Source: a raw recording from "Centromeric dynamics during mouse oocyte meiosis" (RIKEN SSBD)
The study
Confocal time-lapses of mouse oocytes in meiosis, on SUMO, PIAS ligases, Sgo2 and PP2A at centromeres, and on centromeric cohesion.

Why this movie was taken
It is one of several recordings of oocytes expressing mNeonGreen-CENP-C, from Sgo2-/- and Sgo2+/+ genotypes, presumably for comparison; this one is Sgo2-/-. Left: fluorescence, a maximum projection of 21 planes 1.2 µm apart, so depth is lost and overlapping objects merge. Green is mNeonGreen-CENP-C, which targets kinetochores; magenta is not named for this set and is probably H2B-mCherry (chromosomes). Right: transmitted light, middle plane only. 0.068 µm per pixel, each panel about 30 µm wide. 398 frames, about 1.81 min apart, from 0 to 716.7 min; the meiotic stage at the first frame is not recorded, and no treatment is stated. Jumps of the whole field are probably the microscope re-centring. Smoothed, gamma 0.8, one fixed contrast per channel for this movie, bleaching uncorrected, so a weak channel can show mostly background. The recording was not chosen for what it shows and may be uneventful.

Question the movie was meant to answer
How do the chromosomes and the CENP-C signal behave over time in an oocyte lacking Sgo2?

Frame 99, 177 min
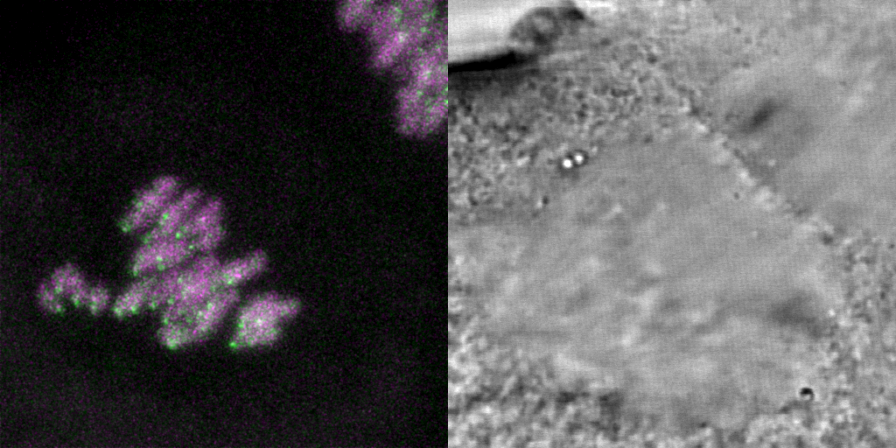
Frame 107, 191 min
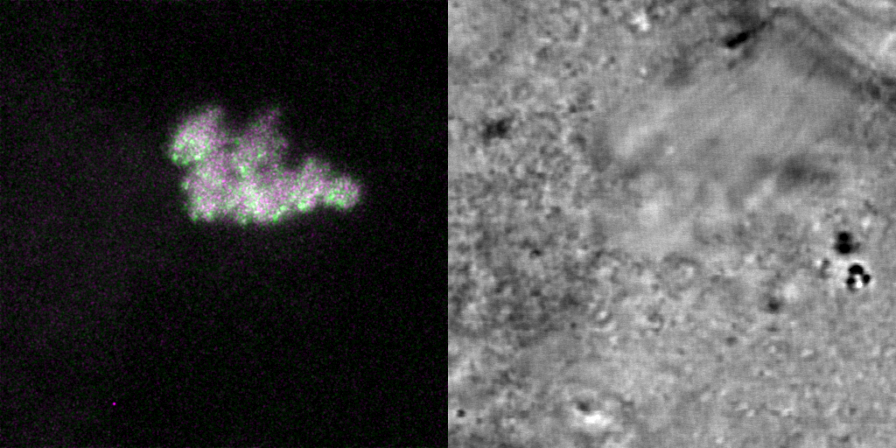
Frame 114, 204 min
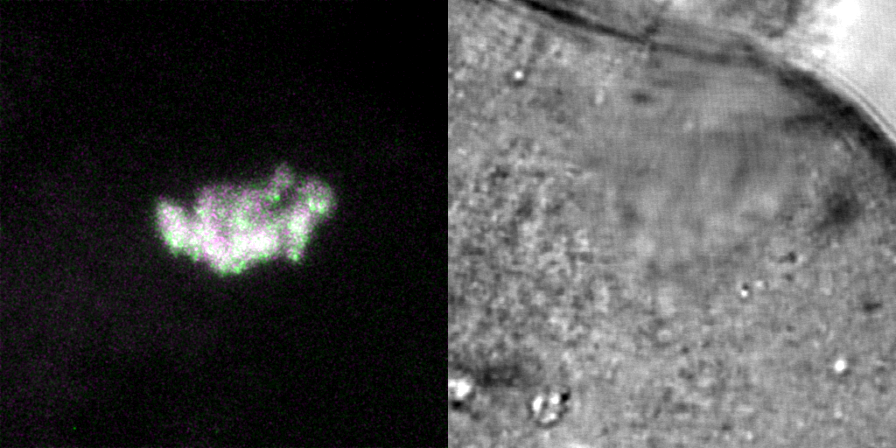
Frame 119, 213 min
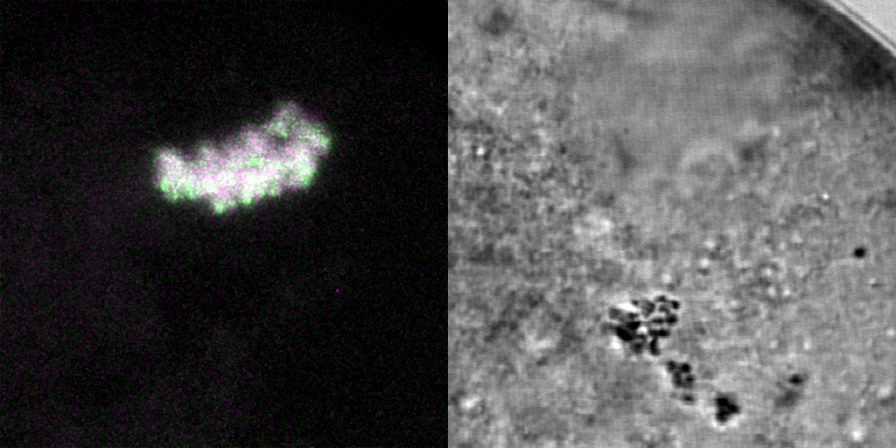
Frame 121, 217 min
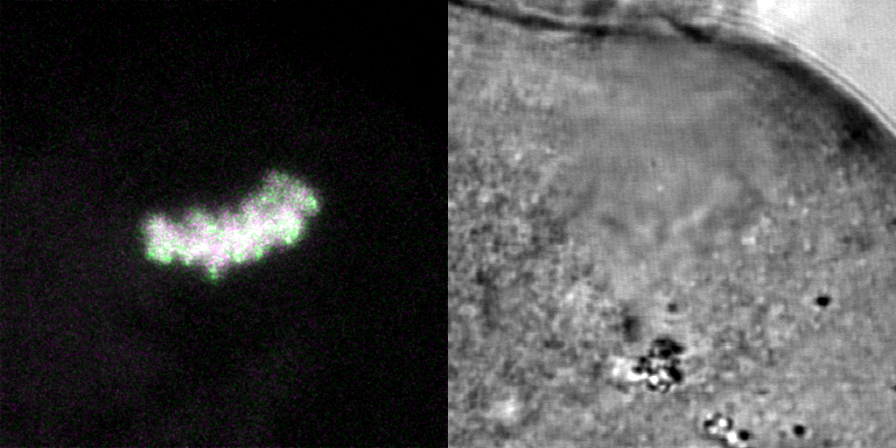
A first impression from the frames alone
CENP-C-channel signal floods whole chromatin in the meiosis I to II interval and is lost as chromosomes individualise. Seen: through late metaphase I (162 min) CENP-C is confined to spots. At 177 min both anaphase sets carry a diffuse CENP-C-channel signal along their arms. In the retained set it is strong by 204-224 min, still present at 246 min and gone by 260-265 min, while spots remain. Earlier measurement in the notes put the peak at about four times the metaphase level, against only about 1.3-fold for H2B, so compaction or bleed-through explains little. The transmitted-light images show no nucleus. Known: CENP-C is normally centromere-restricted, and Cdk1 activity falls at anaphase I and recovers for meiosis II. Inference: a pool of CENP-C may bind arm chromatin when phosphorylation drops, making the haze a possible live readout of the low-Cdk1 window (about 70-80 min). A second Sgo2-/- oocyte of the session reportedly does the same, but no wild-type anaphase was available, so dependence on Sgo2 is unknown. Overexpression could exaggerate it.

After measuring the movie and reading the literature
Centromere marker briefly coats whole chromosomes between divisions
In three of three filmed mouse eggs lacking Sgo2, a tagged centromere protein (CENP-C) spread over whole chromosomes within minutes of their first separation, and in the two filmed long enough it faded after a little over an hour.

The cause is untested: the set I opened has no wild-type anaphase, free mNeonGreen, endogenous CENP-C staining or Cdk1 readout. What follows is firm for the tagged protein in Sgo2-/- oocytes only.

CENP-C normally marks kinetochores. Here it does so until homologs part, and then a diffuse signal covers the chromosome arms. With spots down-weighted, the green/red ratio is flat through metaphase I, unchanged at frame 94 as homologs separate, 1.55-fold at frame 96, 2.4-fold at 98 and nearly 4-fold from 112 to 128. It falls steeply between frames 136 and 145. Arm green reaches 5.4-fold against 1.39-fold for the chromosome channel. Both sets brighten together at first.

The rise occurred in 3 of 3 oocytes with a recorded anaphase I, from two sessions, and the loss in 2 of 2 followed long enough, each about 76 min from half-rise to half-fall. Two oocytes that stayed in meiosis I, one of them wild type, showed no rise, but they do not test genotype. Folds in the two replicates are soft because their metaphase level lies near the display floor.

The signal appears while red density is still below metaphase, so compaction and bleed-through cannot account for it. Maximum projection is an unlikely source: red passes through the same projection, each set carries half the kinetochores, and individual arms are labelled in spread sets. Saturation caps the peak without affecting the onset. Projected sums suggest protein is gained, but they are not volumes, and depletion of the cytoplasm could not be shown.

The first reader tied the loss to individualisation. Main and L5 do show both together. In Fig3C L6 partly resolved chromosomes keep the signal, but this is one oocyte and the movie ends about 67 min after half-rise, before the expected loss. The question stays open. The polar-body set may lose its signal more slowly.

The best explanation is that soluble mNeonGreen-CENP-C binds bulk chromatin between the divisions. A drop and return of mitotic kinase activity fits the timing: Cdk1 falls partially and is quickly restored here, and CDK1 phosphorylation of CENP-C matters for stable CENP-A binding (review). This is inference; other anaphase changes start together. Overexpression, or the tag, may account for the arm signal.

The source paper could not be opened. The nearest paper I opened uses eGFP-CENPC at the same stage and, in passages read, treats it only as a kinetochore label. Chromatin rebinding after dephosphorylation is known for other proteins such as BAF (abstract). Left as new is this timed arm signal of tagged CENP-C.

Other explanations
1. Bleed-through from H2B-mCherry, compaction or display scaling: rejected (0.03). Green/red rises 4-5 fold with fixed contrast in 3 of 3. In Fig3C L6 the plateau has red at 1.07-1.12 but arm green at 5.1-5.5. FigS3E L2 metaphase red rises from 96 to about 170 without a green rise (raw medians).
2. Maximum projection or spot crowding: unlikely (0.03). Each set holds half the kinetochores on a similar or modestly smaller area, red passes through the same projection, and single arms are labelled in spread early-anaphase sets.
3. Overexpression only, endogenous CENP-C remaining centromeric: not excluded, about 0.55 as contributor or full account; compatible with a cell-cycle gate.
4. The mNeonGreen tag or a cleaved fragment binding chromatin: untested, 0.08.
5. Retention in a transient nuclear envelope: unlikely, 0.05. Signal follows separate arms at f96-100 and no nuclear outline is seen in the single transmitted plane.
6. Consequence of Sgo2 loss: untested, 0.2.
7. Individualisation itself sheds the signal: not excluded (0.2). Main and L5 fit it; Fig3C L6 (1 oocyte) weakens it, but that movie ends about 67 min after half-rise.

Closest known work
Nearest: PMC8629431 (opened, passages only). eGFP-CENPC with H2B-mCherry live in mouse oocytes through meiosis I-II. Same type of reporter and stage; CENP-C is labelled as kinetochores, and no arm signal is mentioned in the passages read; its movies were not viewed. Left as new: the transient arm signal, its onset within minutes of homolog separation, and its loss after about 76 min.

PMC12296988 (opened, passages): review citing Watanabe 2019, CDK1 phosphorylation of CENP-C important for stable CENP-A binding in mitosis. Makes a kinase link plausible; no arm binding or meiosis in the passage.

PMC10721191 (opened, passages): fly oocytes; overexpressed CID spreads on chromatin and recruits CENP-C. Ectopic CENP-C on arms, but CID-driven and at metaphase I.

PMC3531500 (opened, passages): fly spermatocytes; CENP-C antibody at centromeres from prophase I to telophase II; no haze in the passages read.

PMC7438335 (abstract only): BAF leaves chromatin on phosphorylation and returns on dephosphorylation at mitotic exit; same kind of switch, different protein.

PMC4418673 (opened, passages): partial Cdk1 inactivation and rapid reactivation between meiosis I and II.

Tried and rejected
Rejected: bleed-through and compaction, saturation (caps the peak, does not affect onset), nuclear reassembly (one plane only), projection and spot crowding.

Inconclusive: cytoplasmic depletion (ring background changed in different directions); dependence on individualisation; first polar-body set, whose ratio was higher than the oocyte set's (0.34 against 0.19 at main f168, 0.17 against 0.08 at L5 f398) and declined slowly (0.18 at main f221). That could mean slower loss there, or crowded spots and unequal bleaching.

Withdrawn on checking: that background is flat, that an off-plate fragment gains too (it could not be identified as one object between frames), and that elapsed time is shown to predict the loss better than individualisation. Expression from injected mRNA is my assumption; the record does not say. A check gave no output and was replaced by a check.

